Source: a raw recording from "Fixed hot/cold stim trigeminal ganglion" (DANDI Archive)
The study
Larval zebrafish with a nuclear calcium indicator in their neurons are imaged by two-photon microscopy while flowing water is warmed and cooled in a fixed sequence. The target is the trigeminal ganglion, which holds the somatosensory neurons of the head; the archive also names the lateral hypothalamus.

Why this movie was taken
It is one of many recordings, several planes per fish, each with its own run of the sequence, and was not chosen for what it shows. Fish 98, 6 days old, nac -/-; Elavl3-H2B:GCaMP6s (nuclei brighten as calcium rises). One plane (index 2) aimed at the ganglion; neighbouring brain and ganglia may be in the field, and no structures are labelled. Single panel, 0-1073 s, 198 frames, each averaging 5.4 s, so brief events are blurred. Pixels 0.434 µm; fixed contrast, gamma 0.75; no motion or bleaching correction. Sideways or depth shifts can mimic activity. Water temperature: 24.5 °C at 0 s, 19.2 at 79 s, 24.6 at 108 s, 29.4 at 161 s, 27.9 at 194 s, 32.3 at 233 s, 31.1 at 316 s, 18.4 at 417 s, 18.1 at 498 s, 24.0 at 539 s, 24.8 at 625 s, 30.4 at 664 s, 30.3 at 743 s, 25.2 at 809 s, 24.1 at 868 s, 18.6 at 927 s, 18.2 at 971 s, 27.9 at 1016 s, 25.1 at 1053 s, 30.8 at 1073 s.

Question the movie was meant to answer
Do neurons in this plane change brightness with warming or cooling, and if so which and when?

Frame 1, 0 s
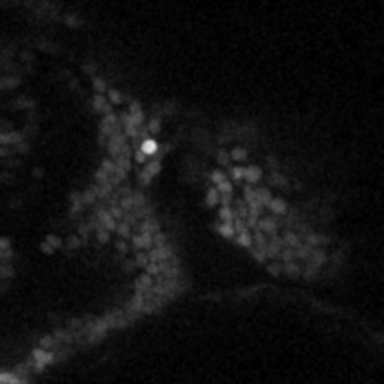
Trigeminal neurons carry touch, pain and temperature from the head: each sends one branch into the skin and another into the hindbrain. In other work, warmth and heat open channels such as Trpv1 in a subset of these cells; how fish sense cooling is less clear. Warming or cooling should therefore recruit only some neurons, either while temperature is changing or for as long as it stays high or low. The calcium entering during firing reaches the nucleus, where H2B:GCaMP6s reports it with a lag and a decay of several seconds, so each rise will look smoothed.

The compact, oval cluster of loosely packed nuclei, set apart from the brain by a dark gap, is probably the trigeminal ganglion, though a neighbouring cranial ganglion is possible. The long band of smaller, denser nuclei beside it is probably brain tissue, which could respond indirectly.

At 24.5 °C, before the first cooling, the ganglion looks quiet: its nuclei are dim, with modest differences that could reflect expression or depth as much as calcium. One round nucleus at the brain's edge far outshines its neighbours. It may be tonically active, or a calcium-loaded, unhealthy or overexpressing cell; only whether it follows temperature can help separate these.

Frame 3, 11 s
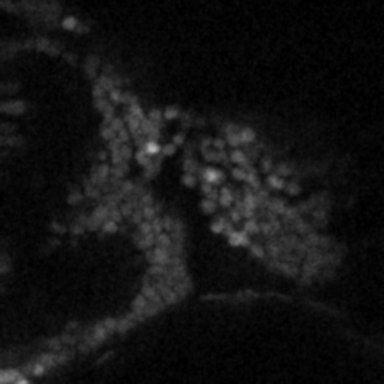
The head is shifting in depth, so this interval shows the ganglion's anatomy rather than its response to temperature. Within 11 s, nuclei across the ganglion and brain are replaced by different neighbours. The 5 s view is intermediate, as expected if the fish is sinking or rising steadily, perhaps as it settles in its mount. Calcium signalling could brighten cells, but it could not rearrange both tissues together.

The new level cuts a broader part of the ganglion, whose neurons reach closer to the brain. A few nuclei now lie in the once-dark gap, so the two tissues are less separate than the first plane suggested.

The bright nucleus at the brain's edge shrinks and dims, probably because the plane now cuts it off-centre. A ganglion nucleus that stands out at 11 s may be active or may simply have entered focus. Neither can be tied to cooling, and the first frame is no longer a safe baseline for individual cells.

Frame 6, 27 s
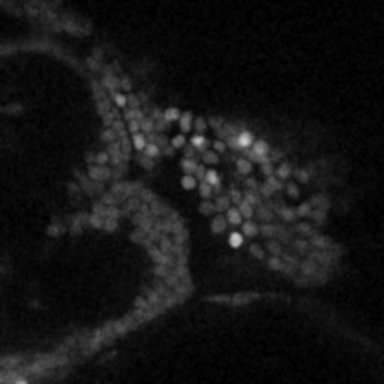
The fish's head is still moving through the imaging plane, so most changes here probably reflect which trigeminal neurons are being sampled. Nuclei keep appearing and vanishing in both ganglion and brain, though from 22 to 27 s several neurons at the ganglion's brain-facing margin keep their places, suggesting the drift is slowing there.

In that margin, one neuron goes from part of an indistinct patch at 11 s to a bright round nucleus by 16 s, then stays bright. Its neighbours sharpen too, so it probably came into focus with calcium or indicator already high. The central neuron that stood out at 11 s fades by 22 s, and the smaller bright nucleus there at 27 s may be a different cell.

Near the outer edge, a neuron brightens steadily from 16 to 27 s and a neighbour emerges beside it. The water has cooled only about half a degree, to 23.9 °C, so an early cooling response would need very sensitive cells and drift remains likely. Two nuclei, one at the seam with the brain and one just inside the ganglion, flare at 27 s alone, as brief spontaneous or touch-like firing would. The brain shows no matching general rise.

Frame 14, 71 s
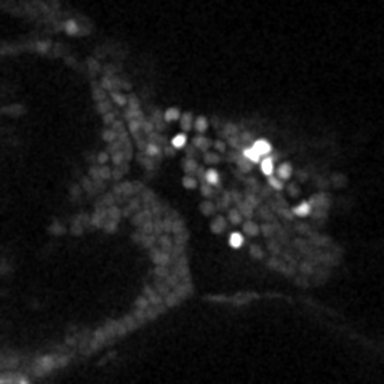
A small subset of trigeminal neurons now shows strong calcium rises, probably the ganglion's first response to cooling. The water slipped only to 23.8 °C by 31 s, then fell steadily by about 0.1 °C each second, reaching 20.0 °C at 71 s.

Recruitment is staggered: two adjacent outer-edge neurons are clearly up by 44 s (22.6 °C), the upper one rising from about 33 s. A neuron near the brain and one farther along the ganglion follow from about 54 s, below 22 °C, and more join by 65 s. The brain-facing marginal neuron, already bright, climbs further. Different cooling thresholds could produce this order, as could sensitivity to changing flow.

Most neighbours keep their places without brightening, so drift cannot explain the main rises, though a depth shift may contribute to the later ones. A central neuron flares at 65 s and dims by 71 s, whereas the outer pair stays high.

The brightest outer-edge neuron at 27 s fades by 54 s, so its rise was probably not a lasting cooling response; the neighbour that emerged beside it is the one that keeps climbing. The main brain band shows no matching rise.

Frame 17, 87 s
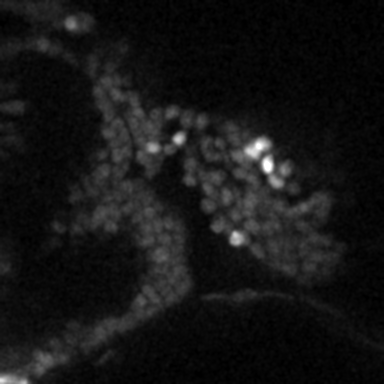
The cooling-associated trigeminal response is now subsiding, with calcium falling at different times in different neurons. The central neuron, already fading at 71 s, is near its neighbours' level by 76-82 s. The brain-facing marginal neuron, the one near the brain and the one farther along the ganglion dim from 82 s, and the last is almost gone by 87 s. The outer-edge group holds out longest, its upper members dimming clearly only at 87 s, although display saturation could hide an earlier fall.

Water is at 19.2 °C at 79 s and back to 24.6 °C by 108 s, so rewarming probably withdraws the drive; adaptation to cold is the alternative, and likelier for the early central decline. Slow nuclear calcium clearance would smooth either.

Another depth shift from 82 s, which reveals new nuclei among the quiet cells, may exaggerate the losses. One neuron beside the brain instead brightens by 76 s and stays up, perhaps a late responder or a cell entering focus.

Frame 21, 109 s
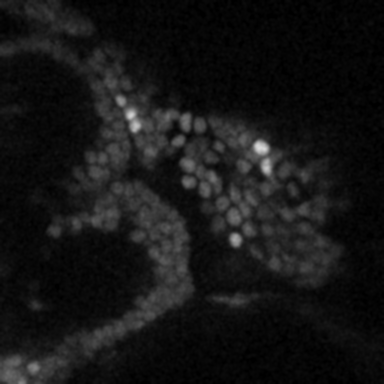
The cooling-linked trigeminal response keeps winding down as the water returns to 24.6 °C by 108 s. Between 87 and 98 s most quiet neighbours hold their positions while much of the outer-edge group, the neuron near the brain and the late responder beside it dim, so falling calcium is a better explanation than drift alone. Two adjacent outer-edge neurons, the first to be recruited, remain bright at 109 s; slow clearance or continued firing could explain that. The brain-facing marginal neuron has fallen to about half its level in the cold.

At 98 s, two other neurons brighten abruptly, one in the ganglion's brain-facing half and one beside the marginal neuron. Both fade from 103 s. They may be brief responses to rewarming, but the first occupies the place of the central neuron that flared during cooling at 65 s, so spontaneous or touch-like firing is at least as likely.

A short row of nuclei along the seam between brain and ganglion brightens from 98 to 109 s, probably with rewarming. Renewed depth drift sharpens and replaces many nuclei by 103-109 s, so some could be entering focus.

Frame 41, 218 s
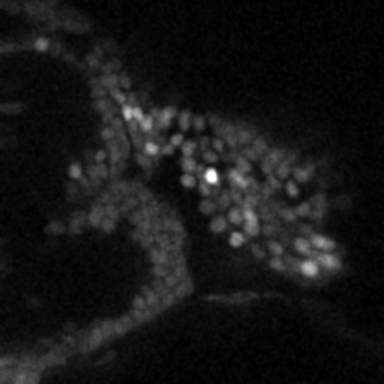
The trigeminal ganglion has moved from its cooling-linked response to what is probably a response to warming, carried by different neurons. The last outer-edge neurons let go first: the upper one is dim by 125 s and the lower nearly so by 147 s, fitting slow clearance or lingering firing once the cold was gone. One seam nucleus stays bright from about 114 to 158 s, then fades by 169 s as the water passes 28-29 °C, while its neighbour brightens again from 174 s.

As water warms from 24.1 °C at 139 s toward 29.4 °C at 161 s, one brain-facing neuron is already intense at 153 s (27.4 °C), fades by 180 s and is back among its neighbours by 202 s. A slender central neuron follows from 163 to 180 s, near 29 °C. Both may signal the warming, though a single burst cannot prove this.

The second rise, from 27.9 °C at 194 s to 32.0 °C at 218 s, recruits more. The slender central neuron returns at 207 s, its second appearance near 29-30 °C. By 218 s another brain-facing neuron is intensely bright, but it also flared at 65 s in cooling and at 131 s in steady water, so it is a poor warmth sensor. A cluster at the far end, faint at 212 s, lights up together. Higher-threshold heat sensors would fit, perhaps Trpv1-expressing cells. A depth shift near 207-218 s may contribute; the main brain band does not brighten alongside.

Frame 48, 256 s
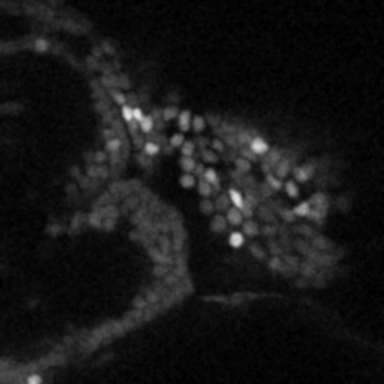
The trigeminal ganglion lets go of its fastest warming responders as the water reaches its warmest so far, 32.3 °C at 233 s. The intensely bright brain-facing neuron and the far-end cluster both hold at 223 s, then collapse by 229 s, once the steep rise has slowed. The cluster's cells may therefore follow the rate of warming or adapt quickly, or a shared movement may have driven them; so fast a fall is surprising for this slow indicator. The slender central neuron that returned at 207 s lasts longer, still bright at 240 s and near its neighbours by 256 s.

A second slender neuron, just farther along the ganglion, fires up by 245 s, peaks at 251 s and is already declining at 256 s. The upper outer-edge neuron of the first cooling then climbs from 251 s, and a brain-facing marginal neuron brightens by 256 s. Most neighbours stay put, so calcium is the better explanation. The water has begun to slip, toward 31.1 °C at 264 s, so the outer-edge cell may sense even this slight fall; a delayed heat response or spontaneous firing remains possible. The main brain band stays largely unchanged.

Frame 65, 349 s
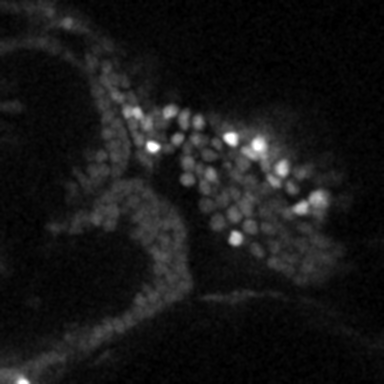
Trigeminal neurons switch from scattered firing in steady warmth to a coordinated response as cooling begins. While the water stays at 31.1 °C, from 264 to 316 s, activity is sparse: the second slender neuron has faded by 272 s, a central pair glows at 289 s, and a slender neuron toward the far end fires from 294 to 310 s and has largely faded by 316-321 s. Such isolated bursts may be spontaneous, touch-like or intermittently heat-driven.

From 332 s one outer-edge neuron intensifies and another, closest to the brain, emerges nearby. By 349 s both are very bright, joined by a far-end neuron and one near the brain. Most neighbours keep their places, so calcium is likelier than drift, though the far-end rise could include a depth shift. Cooling started at 316 s, so these cells respond while the water is still 29.4 °C at 332 s and 27.7 °C at 349 s: they sense falling temperature rather than cold itself. The cell closest to the brain was silent during the first cooling, from 24.5 °C, so it may be tuned to this warmer range. The first outer-edge neuron was already raised from 251 s in warmth, so it is not purely cold-sensitive.

The seam nuclei stay bright through warmth and dim from about 321 s as cooling begins, strengthening a warming link.

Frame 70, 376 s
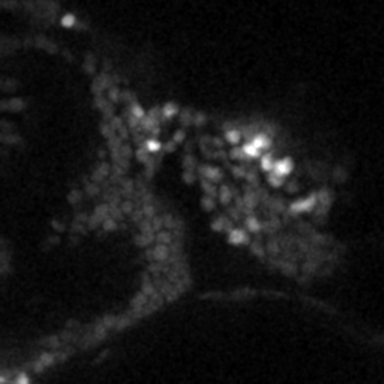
The trigeminal cooling response is probably deepening by recruiting more neurons along the ganglion's outer edge. Two outer-edge cells bright at 349 s are joined by immediate neighbours: one slender neuron emerges by 354-359 s, and another climbs to intense brightness by 365-370 s. Nearby quiet cells largely hold their places until 365 s, so rising calcium is the better explanation for this spread. The water falls from 27.7 to 24.1 °C across these frames, so the staggered order again fits differing thresholds, well above cold, though slow indicator build-up could also contribute.

The outer-edge neuron closest to the brain stays near its peak to about 365-370 s, then drops sharply at 376 s. It may adapt quickly, but many brain nuclei are replaced from 370 s, so a depth shift probably exaggerates its loss. The neuron near the brain stays bright, while one on the brain-facing margin fades gradually, probably leaving focus. The brain band shows no matching general rise.

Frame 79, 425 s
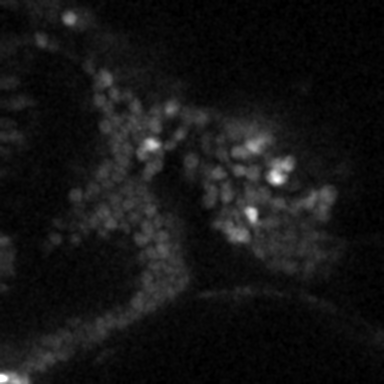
Much of the trigeminal cooling response is fading without any rewarming. The upper outer-edge pair dims progressively from 381 s, the outer-edge neuron closest to the brain is nearly lost among its neighbours by 403 s, and the slender far-end neuron and the one near the brain also weaken. The water is still falling as fast as before, from about 23 °C at 381 s to 18.4 °C at 417 s, so neither cold nor the rate of cooling alone sustains these cells; they probably adapt, or respond only across a warmer range. This makes adaptation a stronger explanation for the first response's decline than I allowed. Depth drift probably contributes, since the plane has moved to a level where several neurons are cut off-centre.

Within the other outer-edge group, one neuron runs the opposite way: dim at 376 s, it climbs to outshine its fading neighbours by 403-409 s and stays bright at 425 s. It may have a colder threshold or slower adaptation, though drift could be centring it.

A brain-facing neuron flares abruptly at 419 s and is still bright at 425 s, perhaps a deep-cold responder or a spontaneous or touch-like burst. The main brain band stays flat.

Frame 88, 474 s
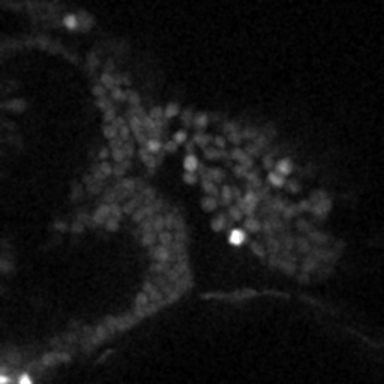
The trigeminal cooling response keeps adapting while the water stays cold, 18.4 °C at 417 s and 18.1 °C at 498 s. After a depth shift by 436 s, most quiet neurons hold their places, yet one outer-edge group sinks to its neighbours' level between 441 and 458 s. The brighter pair in the other group fades more slowly and is still raised at 474 s. That includes the late climber, so slower adaptation now fits it better than a lasting cold signal.

Against this decline, two adjacent neurons at the ganglion's brain-facing tip flare together at 447 s. One is near baseline by 458 s, while the other decays over some 20 s, as slow nuclear calcium clearance would predict. The longer-lasting one sits where a neuron flared during warming at 153 s, and here the water is steadily cold, so a shared touch-like or spontaneous burst is likelier than thermal drive in either case.

The brain-facing marginal neuron, sharpened by the shift, brightens strongly from 458 to 474 s, to the level it reached in the first cooling. It was dimmest during the two earlier warmings, so a sustained cool-driven signal is now plausible. The brain band stays flat, and the 425 s flare is gone by 436 s, perhaps out of focus.

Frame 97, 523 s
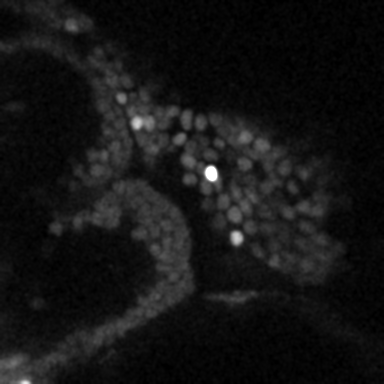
The trigeminal ganglion is finishing its cold response and probably beginning its response to rewarming. The water is 18.1 °C at 498 s, 21.6 °C at 523 s and 24.0 °C by 539 s. The last raised outer-edge pair lets go one cell at a time: the upper neuron falls by 501 s, and the lower fades through 512 s and is lost by 523 s. The upper cell's loss so close to the cold reading favours adaptation. The marginal neuron stays intense through 507 s, then dims as the water starts to warm, which favours lost cold drive.

A brain-facing neuron flares at 496 s in steady cold, subsides by 512 s, and becomes the brightest cell in the ganglion at 523 s. It occupies the place of the neuron that flared in cooling at 65 s and in warming at 218 s, so it fires in bursts at any temperature and its 523 s flare is weak evidence for rewarming.

One seam nucleus brightens from 512 to 523 s, the same cell that rose around the first rewarming, so a response to rising temperature even below 24 °C is plausible there, though a depth shift that sharpens other nuclei by 523 s could contribute. A central neuron's flash at 479 s, in steady cold, was probably spontaneous or touch-like. The main brain band stays flat.

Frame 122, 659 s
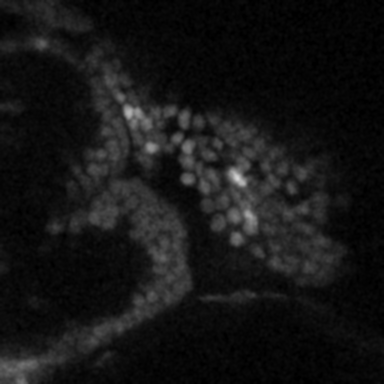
The trigeminal ganglion settles after rewarming, then probably begins a new warming response. With water near 24-25 °C from 539 to 625 s, the outer-edge cold responders stay quiet. The brain-facing neuron that led at 523 s keeps bursting, at 545, 556 and more weakly at 588 s, in nearly steady water, so its firing is probably spontaneous or touch-like.

One seam nucleus is intense from 528 to 566 s, fluctuates, and stays raised to 632 s, then fades by 648-654 s as the water climbs past 28 °C. It behaved the same way after the first rewarming, so it may mark mild warmth reached from the cold. Its neighbour only flares briefly, near 561, 616 and 643 s, without a thermal pattern.

The marginal neuron stays low through 575 s, recovers from 588 to 637 s once warming has all but stopped, and dims again as the water climbs from 625 s. Neighbouring cells show little such change, so it looks cool-driven and suppressed by warming, though its recovery at near-constant temperature shows that temperature is not its only control.

By 654-659 s, as water approaches 30 °C, the slender central neuron reappears, as it did near 29-30 °C in both earlier warmings, and another signal appears nearer the margin. A small depth shift may contribute, but the repeat favours warm-sensitive firing. The main brain band shows no general rise.

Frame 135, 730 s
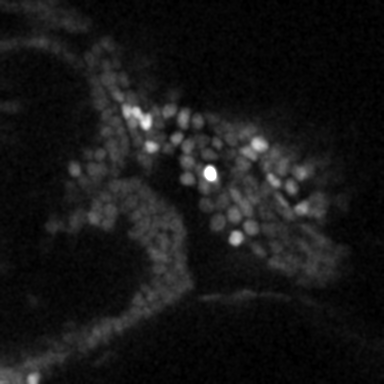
The ganglion's warming response peaks as the water reaches 30.4 °C at 664 s: the far-end cluster that lit up at 218 s fires again, at least five neurons together, and is dark by 670 s. The plane holds its depth across this flash, so it is probably calcium. Firing twice at the end of a steep rise to 30-32 °C, then stopping while the heat persists, suggests a transient warming signal, although a shared movement triggered by heat, or touch, could also recruit neighbours. So quick a loss remains surprising for this slow indicator.

The slender central neuron outlasts the cluster, fading over some 35 s to 686-697 s, fitting adaptation. Outer-edge neurons then take over in steady warmth, with 30.3 °C still at 743 s: one climbs from 670 s, and the upper outer-edge neuron, very bright by 697 s, stays raised to 730 s. It also rose late in the previous warm period, so treating it as only cold-responsive was too simple.

One brain-facing neuron bursts from 686 to 697 s, is near its neighbours by 708 s and flares harder at 730 s; its earlier bursts came at every temperature. A slim neuron toward the far end flashes at 686-692 s and again from 719 s, as it did in the previous warm spell. The marginal neuron partly recovers by 708 s and seam nuclei remain bright; the main brain band stays flat.

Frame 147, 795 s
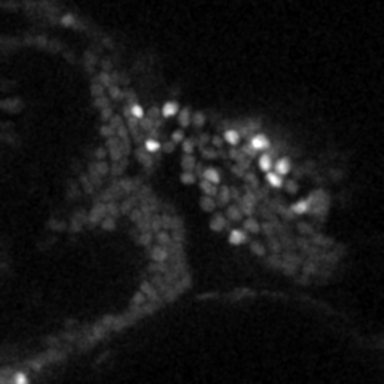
The trigeminal ganglion launches another coordinated response, probably to cooling that starts while the water is still warm (30.3 °C at 743 s, 25.2 °C at 809 s). From 763 s a neuron near the brain and a slender outer-edge neuron strengthen; an upper outer-edge neuron stands out by 773 s, and its neighbours join by 784-795 s. Most quiet cells between them keep their places, favouring calcium over drift, although a depth shift by 795 s may contribute to the latest rises. Recruitment before the water is cold again suggests that falling temperature is the main drive.

The brightest outer-edge cell of the warm period fades by 741-752 s, then reappears strongly at 784 s, weakening my suggestion of sustained warm firing there. Most seam nuclei dim by 773 s, fitting loss of warm drive, but one stays intense.

The brain-facing burst is largely over by 741 s; its neighbour then climbs, peaks near 763 s and fades by 784 s. Its early rise makes spontaneous or touch-like firing plausible. The main brain band stays flat.

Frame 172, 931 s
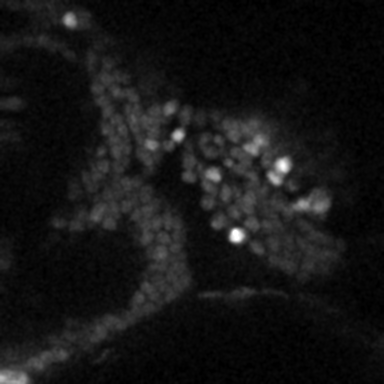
The trigeminal ganglion adapts to one cooling step, then probably responds more sparsely to the next. As the fall slows, from 25.2 °C (809 s) to 24.1 °C (868 s), the central neuron and outermost brain-side responder dim by 817 s, and most of the outer-edge group by 839-861 s. Their loss without rewarming again favours a signal of falling temperature over lasting cold.

One outer-edge neuron instead stays raised, intensifies by 844-861 s and is joined by its neighbour at 877-888 s. Both dip at 910 s and return at 931 s, so they may fire in bursts, although small depth shifts could contribute.

By 931 s, with water at 18.6 °C (927 s), an upper outer-edge pair and the neuron near the brain brighten, while the far-end signal, raised from 888 s, broadens. The neuron near the brain also joined the first cooling only below about 22 °C, so it may have a colder threshold. The central neuron brightens too, but it has burst at every temperature, so this says little about cold. Fewer responders than in the falls from above 30 °C could reflect adaptation, or cells tuned to warmer ranges.

The marginal neuron becomes intense by 861 s, after the water has lost 6 °C since 743 s, and stays so, in keeping with sustained cool drive. The seam nucleus that had stayed intense fades by 839 s. The main brain band stays flat.

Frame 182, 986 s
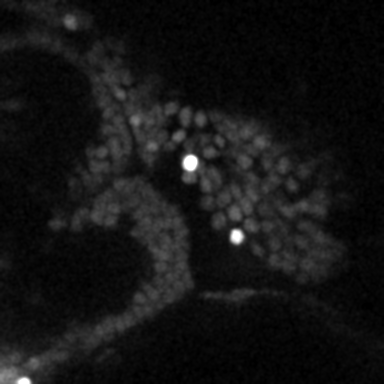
The trigeminal ganglion adapts again in steady cold (18.6 °C at 927 s, 18.2 °C at 971 s), then one brain-facing neuron flares as rewarming starts. The central neuron fades first and is lost by 959 s. The far-end signal subsides through 970 s, while the brightest outer-edge neuron outlasts its lower partner and nears its neighbours' level only at 986 s. A depth shift by 959 s may exaggerate some losses, but the staggered fading mostly precedes rewarming, which begins after 971 s, so cells appear to adapt at different rates.

The brain-facing neuron appears at 959 s, weakens by 975 s, then becomes intense at 986 s, with the water near 21 °C, while close neighbours stay put. It occupies the place of the neuron that flared in warming at 153 s and in steady cold at 447 s, and is not the one that led at 523 s. Its rise at 959 s also came in steady cold, so a spontaneous or touch-like burst is at least as likely as a rewarming response.

The marginal neuron stays bright throughout, as a sustained cool signal would. The main brain band stays flat.

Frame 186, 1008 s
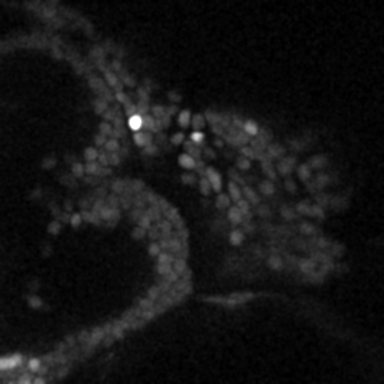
The ganglion is probably shifting to a rewarming response led by a seam nucleus, as the water climbs from 18.2 °C (971 s) toward 27.9 °C (1016 s). That nucleus brightens from 991 s (about 23 °C), while its neighbours hold their places, and is intense by 1002-1008 s. The same seam nucleus rose around both earlier rewarmings from cold, so a third repeat strengthens a warming link, even if not every seam cell tracks temperature. An adjacent nucleus flares at 1002 s and fades by 1008 s, as it has at unrelated times.

The marginal neuron dims sharply from 991 s, as it did in the earlier warmings, which fits lost cold drive, although a depth shift by 1002-1008 s probably deepens the fall. The brain-facing neuron nearer the seam lets go from 997 s. Falling while warming continues, it looks at most transiently warm-driven, and spontaneous or touch-like firing remains likelier.

Brief signals beside it at 997-1008 s, and an outer-edge neuron from 1002 s, could be new responders, but the depth shift is replacing nuclei in both tissues. The other outer-edge cells and main brain band show no clear rise.

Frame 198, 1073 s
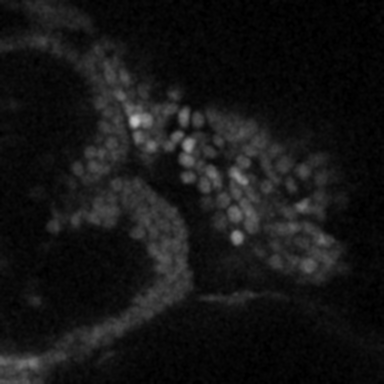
The trigeminal ganglion is probably giving brief responses to two warming steps, with mixed activity during the cooler interval between them. Near 27.9 °C (1016 s), the slender central neuron flares at 1019 s and is near its neighbours by 1034 s. The intense seam nucleus also fades by 1024 s, when a jump in depth may exaggerate both losses. Both return modestly by 1073 s as water climbs from 25.1 °C (1053 s) to 30.8 °C. The slender neuron has now appeared in every warming to about 28 °C or more, making it the ganglion's most consistent warming responder.

The marginal neuron climbs from 1029 to 1062 s, as the water cools, then dims with warming. This is one more cycle of brightening in cooler water and dimming with warming, so sustained cool drive is likely, even though it also varied at steady temperature.

One brain-facing signal I called brief instead stays intense through 1051 s, as does the outer-edge neuron; both dim at 1057 s and are largely lost by 1062 s. The plane holds its depth meanwhile, so falling calcium at the start of rewarming is likelier than drift. A far outer-edge neuron strengthens by 1062 s, perhaps with cooling. The main brain band stays flat.

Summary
Trigeminal neurons carry touch, pain and temperature from the head's skin to the hindbrain, and nuclear GCaMP6s reports their firing with a lag. The cluster imaged here, probably the trigeminal ganglion, responded sparsely and in sequence. During the first cooling, outer-edge neurons rose by 44 s, others followed to 65 s, and all declined unevenly around rewarming. Cooling again recruited outer-edge neurons from 332 s and 763 s, while the water was still near 29 °C. Many faded without rewarming, so these cells probably signal falling temperature and adapt. A smaller set responded around 931 s.

Warming recruited different cells. A slender central neuron fired in every warming to about 28 °C or more (163-180, 207-250, 654-686, 1019 and 1073 s), and a far-end cluster flashed together at 218-223 s and again at 664 s. One seam nucleus brightened at each rewarming from cold. A marginal neuron did the reverse: bright in cool water, it dimmed with warming.

Other neurons burst at all temperatures, perhaps spontaneously or to touch. The main brain band stayed flat, and depth drift recurred throughout.

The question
Yes for a minority of neurons. With cooling, outer-edge groups and a neuron near the brain rose at 44-71, 332-376 and 763-795 s; where frames at a similar depth but another temperature could be compared, the leading cells were dim, so drift alone cannot explain them. The marginal neuron was about twice as bright near 18-21 °C (468-507, 855-986 s) as near 29-30 °C. With warming, the slender central neuron and the far-end cluster are the best candidates because they repeated. The brain-facing flares at 153, 218, 523 and 986 s are poor evidence, since the same nuclei also burst in cooling or steady water.

Depth remains the main limit, because the plane returned to similar levels at similar stages of the sequence, as it also did in another plane of this fish. The first cold spell after warmth (about 376-430 s) hides several cells. Saturated nuclei and 5 s averaging blur the true onsets.

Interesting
1. Cooling responders cluster along the ganglion's outer edge and seem to divide the temperature range. The outer-edge neuron closest to the brain fired in both falls from above 30 °C but not in the falls from 24 °C, whereas the neuron near the brain joined only below about 22 °C in the first and last falls. Moderately sure, though the upper outer-edge cell also fired late in both warm spells. In a second larva, a few nuclei beside the brain also brightened in every fall. Test with motion-corrected volumes, steps from several baselines, and tracing of skin branches.

2. The far-end cluster fired as a group twice, each time as a steep rise ended at 30-32 °C, and went dark within about 10 s despite continued heat. It could be a transient heat signal, perhaps from Trpv1-type cells, or touch from a heat-evoked movement. Moderately sure of the activity, unsure of its cause. Test with slow and fast ramps to the same temperature, tail tracking and paralysis.

3. One seam nucleus rose at all three rewarmings from cold and twice faded above about 28 °C. It could be a hindbrain relay cell or another sensory neuron. Low to moderate confidence, because rewarming also shifts the plane. Test with a calcium-insensitive nuclear marker, anatomical registration and ganglion ablation.

